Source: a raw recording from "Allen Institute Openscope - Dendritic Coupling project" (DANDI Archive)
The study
Awake head-fixed mice, free to run on a wheel, watch a screen while a dual-beam two-photon mesoscope records two depths of a visual cortical area at once. After habituation to Gabor-patch sequences and natural movies, later sessions include violations of their patterns. The study asks whether coupling between apical dendrites and cell bodies depends on how well visual input matches predictions.

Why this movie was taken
It is one of many recordings, not chosen for what it shows, and may be uneventful. Male mouse 634402 (Cux2-CreERT2;Camk2a-tTA;Ai93, 142 days old), posteromedial visual area. GCaMP6f in layer 2/3 pyramidal neurons brightens as calcium rises with activity. Left: nominal depth 50 µm, aimed at apical dendrites (may include upper somata). Right: 166 µm, aimed at cell bodies. Bright cells can ghost at the same spot in the other panel. Stimuli: 'worms' forward then reversed 0.7-9.7 s; 'worms' reversed 10.7-19.7 s; 'Touch of Evil' reversed then forward 20.7-29.7 s; 'flower' reversed 30.7-39.7 s; 'worms' forward 40.7-49.7 s; blank screen between movies. Running speed is about 0 (1 cm/s at 10-12.5 s). Recorded at 9.5 Hz, 3 raw frames averaged per frame (about 0.32 s); motion-corrected and denoised by the authors. Contrast is fixed separately per panel, gamma 0.7. Scale not recorded.

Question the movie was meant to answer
Does activity in either plane change with movie onset, playback direction or blank periods, and how do the two planes compare?

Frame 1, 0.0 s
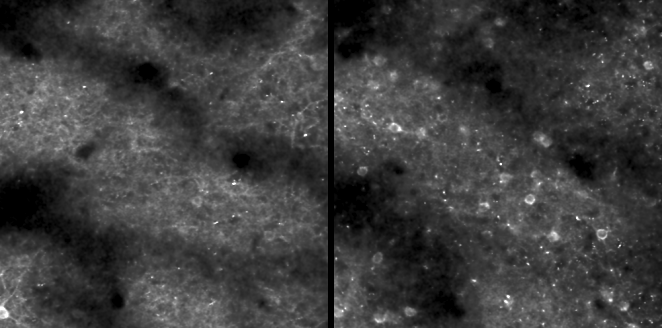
Layer 2/3 pyramidal neurons in this posteromedial visual area send apical dendrites toward the pial surface, where feedback from higher areas and thalamic input arrive; their somata and basal dendrites receive much of the local and feedforward drive. Spikes, and in dendrites synaptic or regenerative events, admit calcium that GCaMP6f reports, rising within tens to hundreds of milliseconds and decaying more slowly. The recording will test whether movie onset, reversed playback or blank screens shift activity at either depth, and whether apical and somatic signals move together.

The shallow plane is mostly a dense felt of fine processes, with some branches running in-plane and one bright cell body with radiating dendrites at the tissue's edge. Deeper, scattered somata appear as rings because the indicator fills cytoplasm but is largely excluded from the nucleus. Blood vessels lack indicator, and they and their shadows probably cause the dark bands and holes crossing both planes. The small bright puncta could be dendrites or axons in cross-section, or autofluorescent granules such as lipofuscin; only fluctuation would identify active ones.

The screen is blank and the mouse still, so this is a pre-stimulus reference. A few rings are brighter than others, but one frame cannot separate recent firing from high expression or resting calcium.

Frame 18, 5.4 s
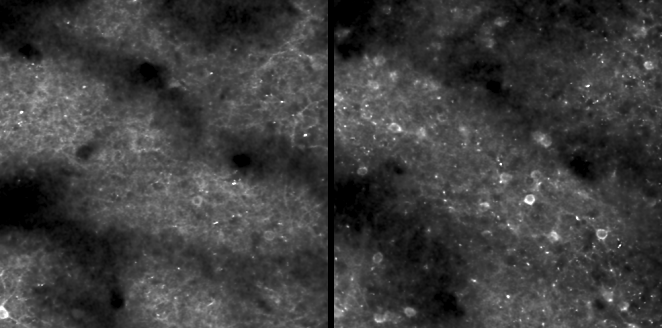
After the "worms" movie begins, individual layer 2/3 pyramidal cells fire in brief, staggered bursts rather than as a population. One deep soma near the tissue's edge brightens together with its proximal processes at 1.9 to 2.5 s and has faded by 3.5 s, when a different soma, far from it, peaks; that one is dim again by 4.4 s. A central soma brightens modestly at 1.6 s, relaxes, and is bright again at 5.4 s. A few puncta at both depths flare within the first 1.5 s, so these at least are probably active processes rather than static granules; their rise begins before movie onset, so they are not onset responses. Sparse firing like this is typical of layer 2/3, although imaging at population scale misses most isolated spikes [PMC8060029], so the quiet cells may not be silent. Without repeats, these events cannot be tied to movie content.

The apical felt shows no comparable sustained change. The faint shallow rings, and a brief shallow glow at 3.5 s, sit at the same positions as bright deep somata and are only about a fifth to a quarter as strong, so they are probably ghosts rather than dendritic coupling.

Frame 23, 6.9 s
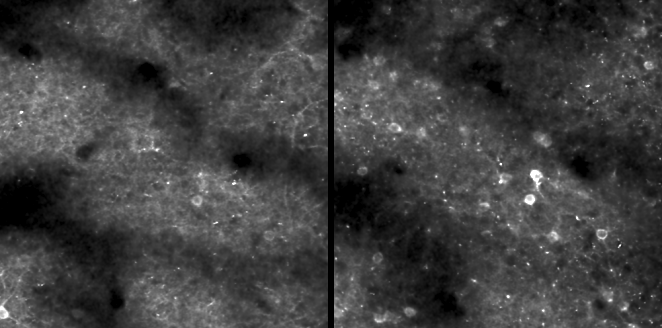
The central pyramidal cell now fires a strong burst: calcium in its soma jumps by 5.7 s and stays saturated through 6.0 s, and its cytoplasmic ring reappears by 6.9 s. Its likely shallow ghost, which is less saturated, peaks at 6.0 s and has lost most of its rise by 6.6 s. This fast rise and slower fall fits a run of spikes followed by calcium clearance and GCaMP6f unbinding. Meanwhile the deep soma near the tissue's edge that burst at about 2 s fires again, more weakly, at 6.3 to 6.6 s.

As the central cell recovers, a close neighbour, dim until 6.6 s, lights up at 6.9 s along with a proximal dendrite, probably through back-propagating spikes, and a third soma beside them starts to brighten in the same frame. Nearby cells can therefore fire apart or together; one such sequence does not show that the first drove the others.

The matching bright soma in the shallow plane is most likely a ghost. At 6.9 s, however, a small cluster of shallow processes brightens away from these somata, with no deep signal directly beneath, so it is probably genuine local dendritic or axonal activity. Whether it belongs to either newly active neuron cannot be traced. The exact reversal time is not given, so none of this can be assigned to playback direction.

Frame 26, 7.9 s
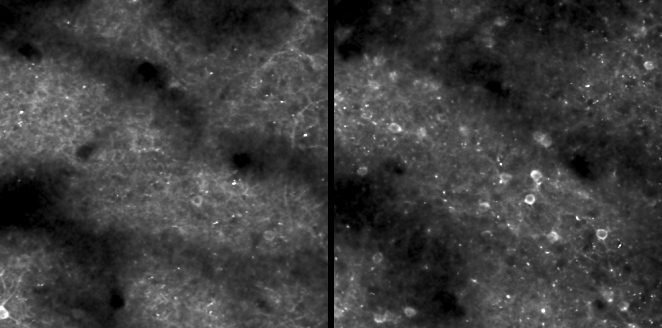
Two neighbouring pyramidal cells complete bursts together. Calcium in the second cell's soma and proximal dendrite peaks around 7.3 s, is still high at 7.6 s and has fallen by 7.9 s, when the cytoplasmic ring is visible again and the dendrite has nearly faded. The thin dendrite probably clears faster because of its higher surface-to-volume ratio. A third soma just beside the pair, with a fine ascending process, rises and falls on almost the same schedule, so these two may share a drive. The first cell keeps declining, so it shows no sign of being re-excited by its neighbours.

The shallow cluster also peaks at 7.3 s, is fading at 7.6 s and is gone by 7.9 s. This shared time course makes it a candidate for part of an apical tuft invaded by back-propagating spikes or a dendritic event, but it fits the third cell as well as the second. Common input to other neurons' dendrites, or active axons, would look the same. A short shallow process nearby flashes mainly at 7.3 s, while most of the felt stays steady, so the apical activity is local rather than layer-wide.

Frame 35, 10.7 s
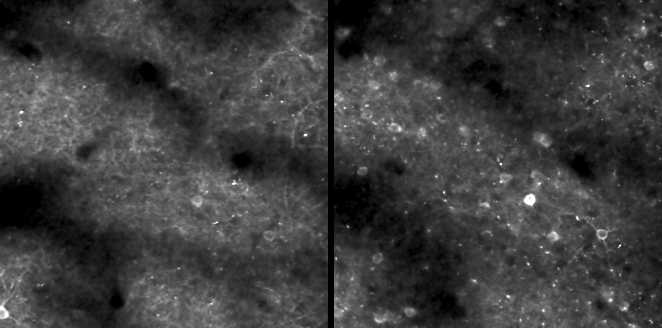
Two layer 2/3 pyramidal cells burst together late in "worms", and one of them fires again as the next movie starts, without a population-wide shift. A deep soma beside a vessel shadow at the field's edge is faintly bright at 8.8 s, saturated from 9.2 to 9.8 s and nearly back to baseline by 10.7 s, so its burst began before the screen went blank. The central cell, which had been recovering, fires strongly in the same frame, 9.2 s, then relaxes and fires again at 10.7 s, about 1.5 s later. Shared drive could explain the joint firing, but so could chance. The second central peak falls at the blank-to-movie transition, but also as slow running begins, and this cell has burst before, so it cannot be called an onset response.

Another deep neuron's radiating dendrites look slightly clearer from 9.8 s, with little change in its soma. The authors' denoising spreads each calcium event over about 3 s on either side at roughly a tenth of its peak, so a faint, steady change like this cannot be dated to this moment or read as early dendritic input.

The apical felt stays steady through movie offset; its faint somatic glows match bright deep cells and are probably ghosts.

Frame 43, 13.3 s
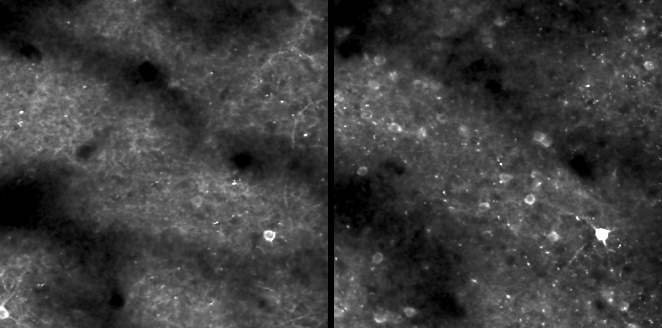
One layer 2/3 pyramidal cell, the deep neuron with radiating dendrites, begins a strong, prolonged discharge. Its soma brightens from 12.0 s and saturates with its proximal dendrites by 12.9 s, staying there at 13.3 s. This climb over about a second suggests repeated spikes adding calcium faster than it is cleared. The matching shallow ring is probably its ghost; being less saturated, it shows the signal still rising between 12.9 and 13.3 s, with the nucleus still relatively dark.

The thin outer dendrites brighten less than the soma but rise with it, reaching their highest level at 13.3 s. Back-propagating spikes would produce this, though local dendritic input is not excluded.

The central cell recovers, its ring visible by 11.4 s, so reversed "worms" does not sustain its firing. The new discharge starts over a second after movie onset and grows as running ends, so neither clearly explains it. In the apical plane, a short process among the dendrites of the bright shallow cell at the tissue's edge flashes at 11.0 to 11.4 s with no deep counterpart, probably a local dendritic or axonal event; that cell's nearly saturated body does not visibly change. Other somata and the rest of the felt stay largely steady.

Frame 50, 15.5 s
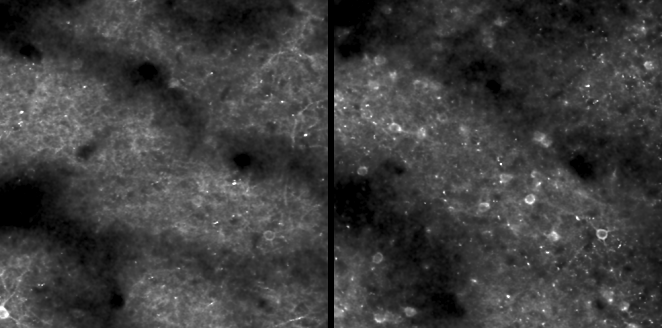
The pyramidal cell that had been firing strongly now stops or sharply slows, and calcium clearance takes over. Its soma stays saturated through 13.6 s, while its likely shallow ghost, still bright then, is clearly dimmer by 13.9 s, placing the peak near 13.3 to 13.6 s. By 14.5 s the deep soma's cytoplasmic ring is back and its stout proximal dendrites have mostly faded. Pumps and exchangers probably remove the calcium while GCaMP6f unbinds. The thin outer dendrites also fall from their peak by 13.9 s, in step with the soma, which supports spikes invading them; the faint glow that lingers there is within what denoising spreads around a strong event.

The burst ends while reversed "worms" is still playing and the mouse is still, so the movie's presence alone does not sustain it.

In the apical plane, one thin in-plane process near the tissue's edge starts to brighten at 14.5 s and is brightest at 15.1 to 15.5 s. No deep structure there brightens to match, so it is probably local dendritic or axonal activity from an untraced cell. The rest of the felt stays steady.

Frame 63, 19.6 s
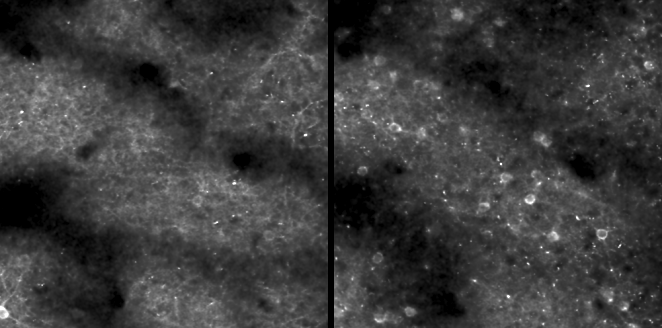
Layer 2/3 activity stays sparse through the rest of reversed "worms", and the clearest event is in the apical plane. At 17.0 to 17.7 s a long thin shallow process near one edge lights up along part of its length, brightest at 17.4 s, together with several shorter fragments elsewhere in the felt, and all are dim by 18.0 s. No deep structure brightens beneath them, so this is probably real activity in dendrites or axons of untraced cells. The scattered pieces could belong to one arbor or to several neurons sharing input. In the deep plane a small cluster of processes beside a vessel shadow also brightens at about 17 s, far from the shallow ones, so a link is possible but untested.

The shallow process that peaked at 15.1 s is almost back to baseline by 15.8 s, so its event lasted about a second. At 15.8 to 16.1 s a separate shallow spot and a small deep structure beside a ring-shaped soma flash, and the central cell fires weakly at 16.1 s.

The previously bursting cell keeps its cytoplasmic ring, with no renewed strong firing. At 19.6 s, a previously dim deep soma fills with signal, probably from new spikes. It brightens just before the nominal movie end, so it is unlikely to be an offset response.

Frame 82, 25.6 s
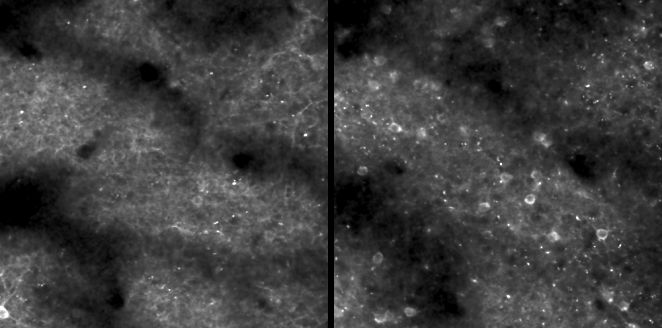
Two layer 2/3 pyramidal cells burst around the blank, and apical activity then appears separately. The deep soma that was filling at 19.6 s is brightest at 20.5 s, partly clears by 21.1 s, rises again to a smaller peak at 21.8 s and is close to baseline by 23.0 s. Its first burst therefore began before the screen went blank, while the second falls about a second after reversed "Touch of Evil" starts. Near the field's centre, another deep soma brightens at 20.8 s, peaks at 21.1 s and has recovered by 21.8 s. This rise follows movie onset within about half a second, so a visual response is possible, but most cells stay unchanged and one event could be chance. The central cell brightens weakly around 22 s.

At 25.6 s, a thin, beaded in-plane process lights up along the vessel-shadow border of the apical felt, with no matching deep signal. It is probably a dendritic branch or axon of an untraced cell, active without any visible somatic burst. The reversal time is unknown, so playback direction cannot be credited.

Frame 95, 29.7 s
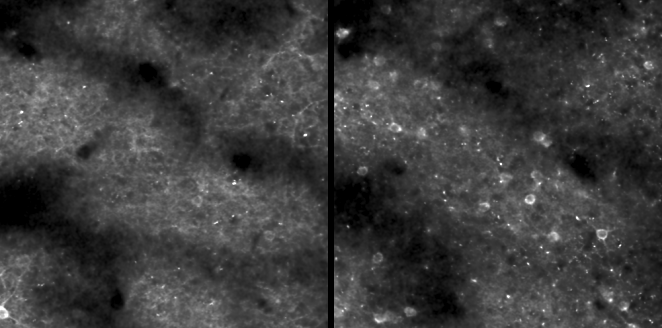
Three layer 2/3 pyramidal cells fire at different times late in "Touch of Evil". The central cell's close neighbour, which burst at 7.3 s, fires again more weakly at 27.1 s, and the third soma beside it brightens in the same frame, as it did before. Repeated joint firing makes shared input, or a connection between them, somewhat more likely than chance. The shallow cluster that lit up with them earlier stays essentially dark this time. Either the weaker burst fails to reach it or it belongs to another cell.

The deep soma beyond the vessel shadow at the field's corner, the same cell that burst at 9.5 s, rises in two steps: partly from 28.1 to 28.7 s, then fully at 29.0 to 29.3 s, and it is dimmer by 29.7 s. Added spikes probably produce the second step, and clearance then outpaces entry. Calcium is already declining at the nominal movie end, so the blank screen did not trigger or end the burst.

Apical activity remains brief and separate. The beaded process peaks at 25.9 s and has largely faded by 26.2 s, when another short, thin process lights up beside a different vessel; it peaks at 26.5 s and is nearly gone by 26.8 s. Neither has an obvious deep counterpart, so both are probably local dendritic or axonal events. Nothing marks a layer-wide response to the change in playback direction.

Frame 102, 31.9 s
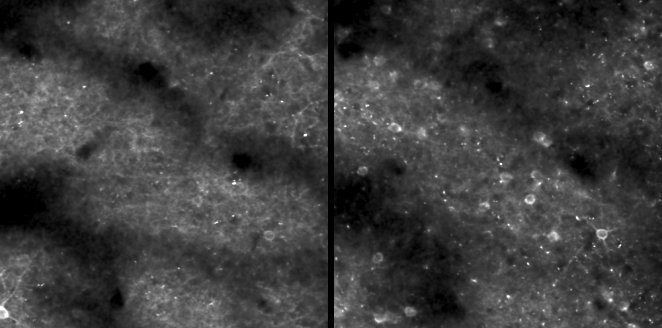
Calcium clearance finishes in the corner pyramidal cell during the blank. Its deep soma, still visible at 29.7 s, dims through 30.0 and 30.3 s and is essentially at baseline by 30.9 s, with no renewed burst as reversed "flower" begins. The decay over about a second is typical of GCaMP6f after a spike run, and because it began before the screen changed, it is not an offset response.

The deep neuron with radiating dendrites shows slightly clearer outer dendrites from about 30.6 s, with essentially no change in its soma. The change is as small and flat as the spread that denoising adds for about 3 s around a strong event, so it does not show that the cell is active now and cannot be counted as a response to movie onset.

The apical felt and most other somata stay steady through blank and onset, again without a layer-wide response.

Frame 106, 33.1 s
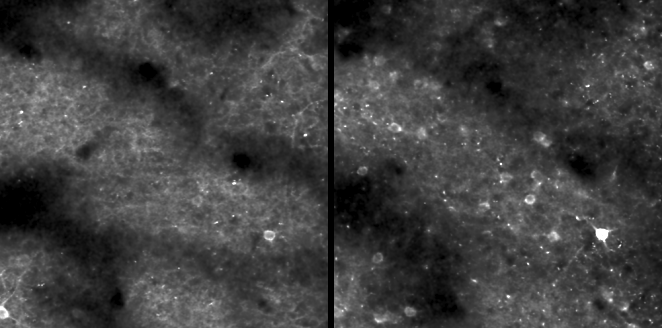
The pyramidal cell with radiating dendrites enters its second strong discharge. Calcium in its soma has barely changed at 32.2 s, is clearly rising in the cytoplasmic ring by 32.5 s, rises further at 32.8 s, and saturates the soma and proximal dendrites at 33.1 s. A run of spikes adding calcium faster than it is cleared would produce this climb over about a second. The likely shallow ghost brightens in step and still shows a dark nucleus, so the signal is mainly cytoplasmic. The thin outer dendrites rise along with the soma, though much less, consistent with back-propagating spikes.

The mouse is still, so running is not required for this cell to burst. Both of its discharges begin between one and two seconds after a reversed movie starts. However, no comparable burst was seen after reversed "Touch of Evil" began, so two events could still be coincidence. The faint dendritic glow before each discharge is not independent evidence of an onset response, because denoising spreads a strong event backward as well as forward in time. Other somata and the apical felt remain steady, giving no evidence of a population-wide or apical response.

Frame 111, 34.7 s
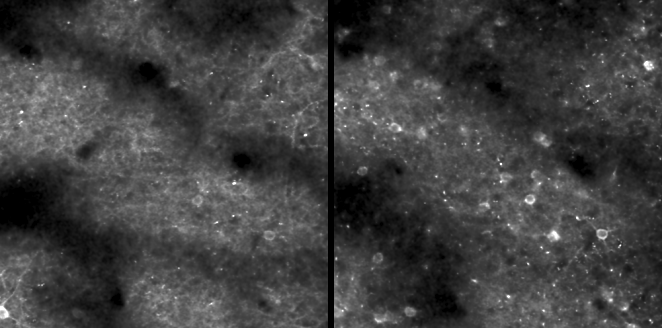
The pyramidal cell with radiating dendrites ends its second discharge while reversed "flower" is still playing, so, as with its first, the movie's presence alone does not sustain firing. Calcium saturates its soma through 33.8 s, but the likely ghost is brightest at 33.4 s, placing the peak there. By 34.1 s the soma's cytoplasmic ring has begun to return and the stout proximal dendrites have mostly faded; the soma dims further through 34.7 s. The fall takes about as long as after the first discharge, as expected if the same pumps and the same indicator unbinding set the pace each time.

As it quiets, two other deep somata brighten at 34.7 s, one close by and one near the far tissue edge. Their simultaneous rise could reflect shared visual input, but a single frame of overlap between two cells could be chance. The apical felt stays largely steady, with no sustained event accompanying either the decline or these new rises.

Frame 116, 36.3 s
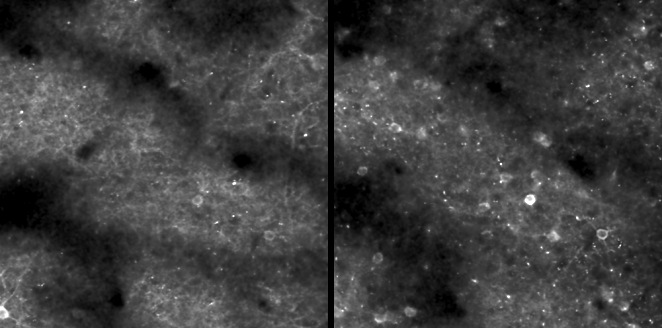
The central pyramidal cell fires another burst midway through reversed "flower". Calcium in its cytoplasmic ring creeps up from about 35.3 s, then jumps at 36.0 s to saturate the whole soma, and by 36.3 s it is already falling, with the darker nucleus reappearing. A few spikes followed by a short, dense run would probably produce this. The mouse is still and the movie has been playing for over five seconds, so neither running nor movie onset is needed. That further weakens an onset reading of this cell's burst at 10.7 s.

The two somata that brightened together at 34.7 s both decline from 35.0 s, the nearer one faster, as expected for calcium clearance after brief firing. Neither rises with the central cell, so the activity remains staggered.

In the apical plane, the only clear change is a somatic ring directly matching the central cell that brightens at 36.0 s, probably its ghost. The surrounding felt stays steady, giving no visible sign of apical coupling to this burst.

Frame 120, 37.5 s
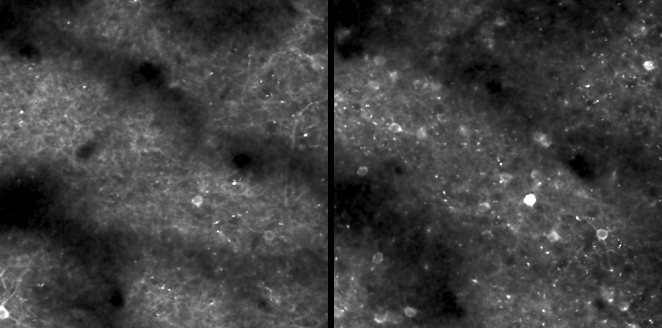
The central pyramidal cell fires a second burst before fully recovering from the first. Its somatic calcium falls through 36.6 and 36.9 s, when the cytoplasmic ring is clear, then turns upward at 37.2 s and saturates the whole soma at 37.5 s. Renewed spikes probably add calcium on top of what remained, and the bursts peak about 1.5 s apart, the same spacing as its pair at 9.2 and 10.7 s. The mouse is still and reversed "flower" plays on, so changing movie content or the cell's own tendency to burst could produce this spacing.

The deep soma near the far tissue edge that brightened at 34.7 s also fires again at 37.5 s. Shared drive is possible, but so is chance.

In the apical plane, the central cell's probable ghost brightens in step. Separately, several short, thin processes scattered over much of the felt, on both sides of the vessel shadow, begin to brighten together from about 37.2 s, without matching deep changes. Their joint, gradual rise and wide spread suggest one branching dendritic or axonal arbor, or input shared by several, rather than a tuft branch of the central cell alone.

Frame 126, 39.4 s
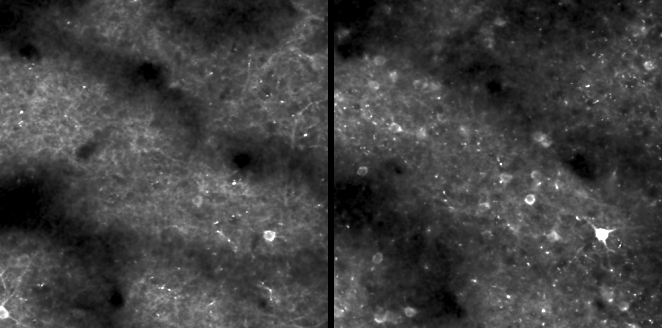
The pyramidal cell with radiating dendrites begins a third strong discharge. Calcium in its soma is flat through 38.8 s, rises slightly in the cytoplasmic ring at 39.1 s, then saturates the soma and stout proximal dendrites at 39.4 s, probably as a dense run of spikes. This burst comes more than eight seconds into reversed "flower" with the mouse still, so movie onset is not required, which weakens the pattern suggested by the first two. It also precedes the nominal movie end and so is not an offset response.

The central cell clears calcium after its second burst, its ring back by 38.2 s. The edge soma peaks around 37.9 s and fades by 38.5 s.

In the apical plane, the scattered processes that began to brighten near 37.2 s form a plateau that lasts through 39.1 s and then steps higher at 39.4 s, still with no deep match. Several of them also brightened together briefly near 25.6 s, so they probably share a source or an input. The plateau outlasts the central cell's burst and starts well before this new discharge, so neither cell alone explains it. One of these processes, beside a vessel, flashes most sharply at 39.4 s and brightened slightly with the same cell's second discharge but not its first, so it is only a weak candidate for that cell's tuft.

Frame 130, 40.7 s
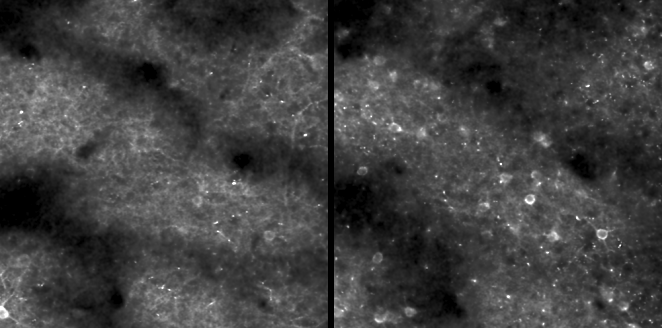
The pyramidal cell with radiating dendrites ends its third discharge after a short burst, and calcium clearance takes over. Its deep soma stays saturated through 39.8 s, but its likely shallow ghost is brightest at 39.4 s and already dimmer at 39.8 s. Calcium therefore peaked before or very close to the nominal movie end, so there is no good evidence that the blank stopped the firing. By 40.1 s the cytoplasmic ring has begun to return and the stout dendrites have mostly faded. The soma dims further through 40.7 s, as expected when calcium is pumped out without renewed strong firing.

The scattered shallow processes that had been active since about 37.2 s reach their highest level at 39.4 to 39.8 s and then decline together through the blank, about halfway down by 40.7 s. Their event therefore lasts more than three seconds, far longer than the other apical events. It began before the movie ended, so it is not an offset response, although loss of visual input could contribute to its decline. A sustained dendritic event or repeated spiking in an untraced neuron, or prolonged input to several, would fit. The process beside the vessel falls with the rest, so its decline gives no special link to the discharging cell.

The central cell's ring stays steady, and there is no population-wide offset response in either plane. Forward "worms" is only just starting, too early to judge an onset response.

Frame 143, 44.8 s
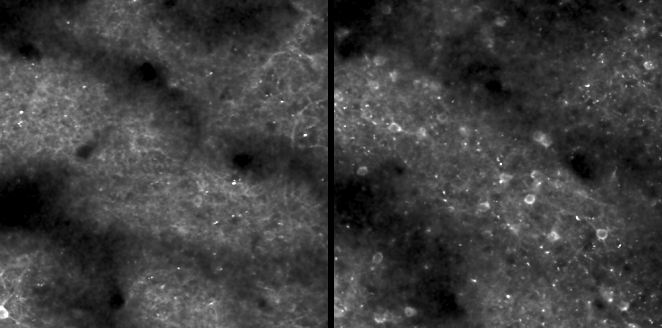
A deep pyramidal neuron beside the central cell fires two brief bursts as forward "worms" returns. Calcium in its soma and adjoining process rises faintly at 41.3 s, peaks first at 42.0 s, partly clears by 42.3 s, then climbs to a higher peak at 43.5 s and is nearly at baseline by 44.8 s. Renewed spiking probably caused the second rise. The first begins within about a second of onset, so a visual response is possible. However, the central cell, which brightened about 0.9 s into the first forward "worms" showing, stays nearly quiet at that point here, so its earlier activity was not reliably driven by this movie.

Separately, a compact spot flares in both planes at the same position at 42.0 s and has subsided by 42.9 s. Its shallow change is nearly as large as its deep one, whereas somatic ghosts reach only about a fifth to a quarter, so crosstalk from the deep plane alone is unlikely. A process spanning both depths, or shallow activity ghosting downward, would fit. A neighbouring shallow process flares with it without a deep match, which supports real apical-plane activity. Another shallow process, among the dendrites of the bright shallow cell, flashes at 42.3 and 43.9 s.

The scattered shallow processes that had been active since 37.2 s return to near baseline by about 42.5 s. The felt shows no layer-wide onset response.

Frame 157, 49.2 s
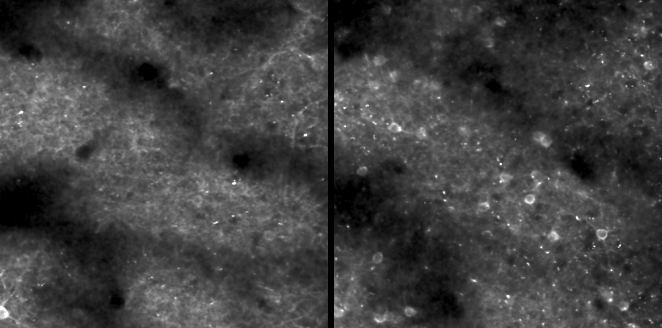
Layer 2/3 is mostly quiet through the second half of forward "worms", with no strong burst visible in any deep soma. The cells that bursted earlier, including the central cell and the one with radiating dendrites, keep clear cytoplasmic rings around dark nuclei, so their calcium stays near its resting level while the movie continues; the third soma beside the central pair brightens only weakly at 45.4 s.

Two compact deep events stand out. Beside a vessel shadow, a small, diffuse patch is dim at 47.0 s, bright at 47.6 s and nearly gone by 48.6 s. A few spikes in a pyramidal cell lying just out of focus could produce this, since the patch has no clear ring, but a local cluster of dendrites or axons would look similar. Nothing beyond a ghost-sized change appears above it. A second, sharper spot next to a ring-shaped soma near the tissue's edge flares from 48.3 s, peaks at 48.6 s and is fading by 49.2 s, while a short shallow process at the same place brightens by about half as much. That is more than somatic ghosts show, so a process crossing both depths is possible, but one event cannot establish coupling.

The rest of the apical felt stays steady. Strong bursts therefore remain intermittent, even with the movie still on screen.

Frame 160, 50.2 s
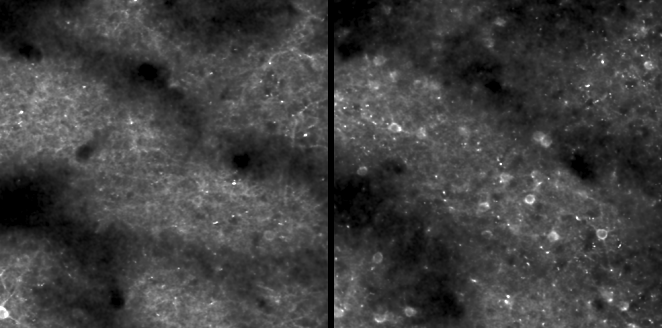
Layer 2/3 passes from forward "worms" into the blank without a visible population response. About half a second after the nominal movie end, the deep somata, including the central cell and the one with radiating dendrites, keep their cytoplasmic rings and dark nuclei, so none shows a strong burst. The blank has only begun, so a slower effect cannot be excluded.

The clearest events are local. Beside a bright punctum in the deep plane, a compact structure brightens by 49.5 s, remains bright at 49.9 s and is dimmer by 50.2 s. It rises just before the movie ends, so it is unlikely to be an offset response. It was also bright in the recording's first, blank frame, so it is a recurrently active element rather than a granule. Its small size and lack of a somatic ring suggest a dendrite or axon cut in cross-section. Only a weak shallow change matches it, about a quarter as large, as expected of a ghost.

In the apical plane, a punctum that flared around movie onset at 0.6 s flares again at 49.9 to 50.2 s, with no deep match. It could respond to screen transitions, but it stayed quiet at the others, so coincidence is as likely. The rest of the felt stays steady.

